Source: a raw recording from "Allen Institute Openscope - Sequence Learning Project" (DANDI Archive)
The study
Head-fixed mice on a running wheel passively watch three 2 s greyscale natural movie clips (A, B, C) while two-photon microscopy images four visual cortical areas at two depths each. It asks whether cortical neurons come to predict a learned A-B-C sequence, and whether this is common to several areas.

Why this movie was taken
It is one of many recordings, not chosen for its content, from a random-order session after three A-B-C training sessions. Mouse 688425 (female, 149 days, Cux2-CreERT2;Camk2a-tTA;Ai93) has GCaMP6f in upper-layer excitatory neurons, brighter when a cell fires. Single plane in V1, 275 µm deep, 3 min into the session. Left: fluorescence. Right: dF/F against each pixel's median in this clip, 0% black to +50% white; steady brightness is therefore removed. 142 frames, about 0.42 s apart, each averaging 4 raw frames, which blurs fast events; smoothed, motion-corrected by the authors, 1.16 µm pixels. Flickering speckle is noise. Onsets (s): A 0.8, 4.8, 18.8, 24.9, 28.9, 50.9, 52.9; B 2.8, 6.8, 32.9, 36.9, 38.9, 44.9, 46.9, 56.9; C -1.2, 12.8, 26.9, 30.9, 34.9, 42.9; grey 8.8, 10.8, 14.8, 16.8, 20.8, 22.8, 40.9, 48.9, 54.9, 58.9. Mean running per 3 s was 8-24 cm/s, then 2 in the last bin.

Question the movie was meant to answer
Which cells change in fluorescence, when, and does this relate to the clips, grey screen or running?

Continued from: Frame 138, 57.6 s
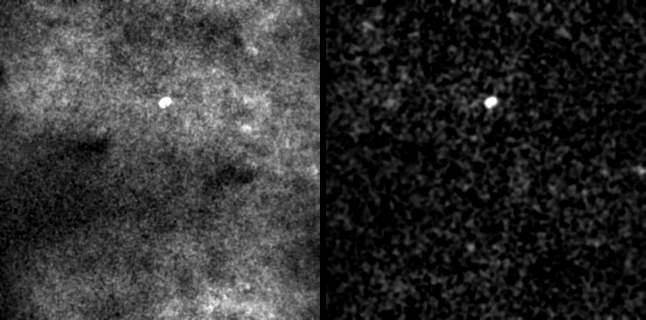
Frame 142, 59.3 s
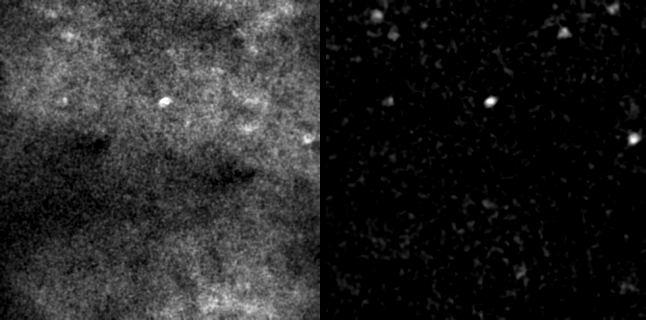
The upper-middle neuron probably fires repeatedly through much of B rather than once: it stays at the dF/F ceiling from 57.6 to 58.9 s, longer than GCaMP6f usually needs to decay after a short burst, and has dimmed only moderately 0.4 s into grey.

An upper-left neuron fires briefly late in B. It goes from weak at 1.2 s to very bright at 1.6 s, then fades to a trace by 59.3 s. It is the cell that was raised 1.4–1.5 s into three earlier Bs (38.3, 40.4 and 46.3 s), so it has now responded at nearly the same moment in four of eight Bs and late in no other clip. Other upper-left cells fire in grey, but not this one, apart from its fading tail. It is a good candidate for a late-B response of variable strength.

A cell near the right edge peaks by 58.5 s and is gone at B's end, while a different right-border cell bursts in grey. An upper-right corner site also rises again 0.4 s into grey. The same site followed four earlier clip-to-grey switches but missed two, and was also raised early in some Bs, so an offset response is plausible but not selective. Mean running is only about 2 cm/s, so sparse firing does not need fast running. Diffuse signal again falls after B, consistent with neuropil quietening when the movie stops.

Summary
Upper-layer excitatory neurons in V1 combine visual input with recurrent, feedback and behavioural signals. When they fire bursts, calcium entry brightens GCaMP6f, which then decays over several hundred milliseconds. Throughout this minute firing was sparse and kept moving between small sets of cells. A right-centre cell burst as A gave way to B (7.1–7.6 s) and again, with its upper-right neighbours, in grey (23.1 s). A left-border group fired late in C (14–15 s). An upper-left neuron burst late in A (30.7 s), handing over to a right-centre neuron that stayed at the dF/F ceiling to 32.4 s, in C. Two upper cells fired in C and then again in B (43.8–45.8 s). Near-silence came early in some greys (40.9 s onset) and late in others (17.7 s). An upper-middle neuron fired in three As (25.2, 52.1 and 53.4–54.7 s) and stayed very bright through B (57.6–58.9 s), so it is not selective for one clip.

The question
Partly. Individual neurons were unreliable, but firing was related to the clips: the cells active at a given moment overlapped about three times more between repeats of one clip than between different stimuli, beyond shuffled labels, although most active cells still differed from repeat to repeat. That is the pattern known for V1, where neurons fire in sparse, well-timed but variable episodes of a natural movie (PMC8397750). The best single candidates are an upper-left cell 1.4–1.6 s into B (four of eight), a lower-border cell 1.1–1.5 s into C (12.8, 26.9, 34.9 and 42.9 s showings), an upper cell at about the same phase of C (three showings, but also one B), and a lower cell and a left-border site late in A. With so few repeats, none is proven. An upper-right corner site rose early in five of seven greys that followed a clip, but also in some Bs. Grey did not silence the population (15.6, 23.1 and 55.5 s). Running continued during lulls, strong bursts persisted at about 2 cm/s (57.6–59.3 s), and 3 s mean speed did not track the number of active sites, so fast running is neither sufficient nor required; finer relations are hidden. The learned A-to-B step occurs twice and B-to-C once, too few to test prediction.

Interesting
1. Neighbours fired together in grey (23.1 s), then went out of step (24.0–24.8 s). This could be a local, recurrently connected ensemble active without a clip. The event is clear, the cause uncertain. Test whether the group recurs above chance in long grey recordings, and whether holographic stimulation of one member recruits the others.

2. Two upper-left cells about 9 µm apart fired in the same order in two consecutive Bs (37.8–38.3 and 39.9–40.4 s), and two left-border sites did so in two As (20.2–20.6 and 52.1–52.6 s). Different features reaching each cell in turn, or a recurrent sequence, could do this; I am unsure, because two repeats are few. Many repeats, and clips cut short or played in reverse, would separate them.

3. Diffuse signal fell at most clip-to-grey switches, then climbed again during unchanging grey (41.6–42.9 and 49.6–50.9 s), and changed more in brighter tissue. That argues against uniform screen-light leakage and for neuropil, which is visually driven and reliable in mouse V1 (PMC5519560). I am moderately confident; focal shift could mimic part of it. Compare with pupil size, screen luminance and a calcium-insensitive red marker.

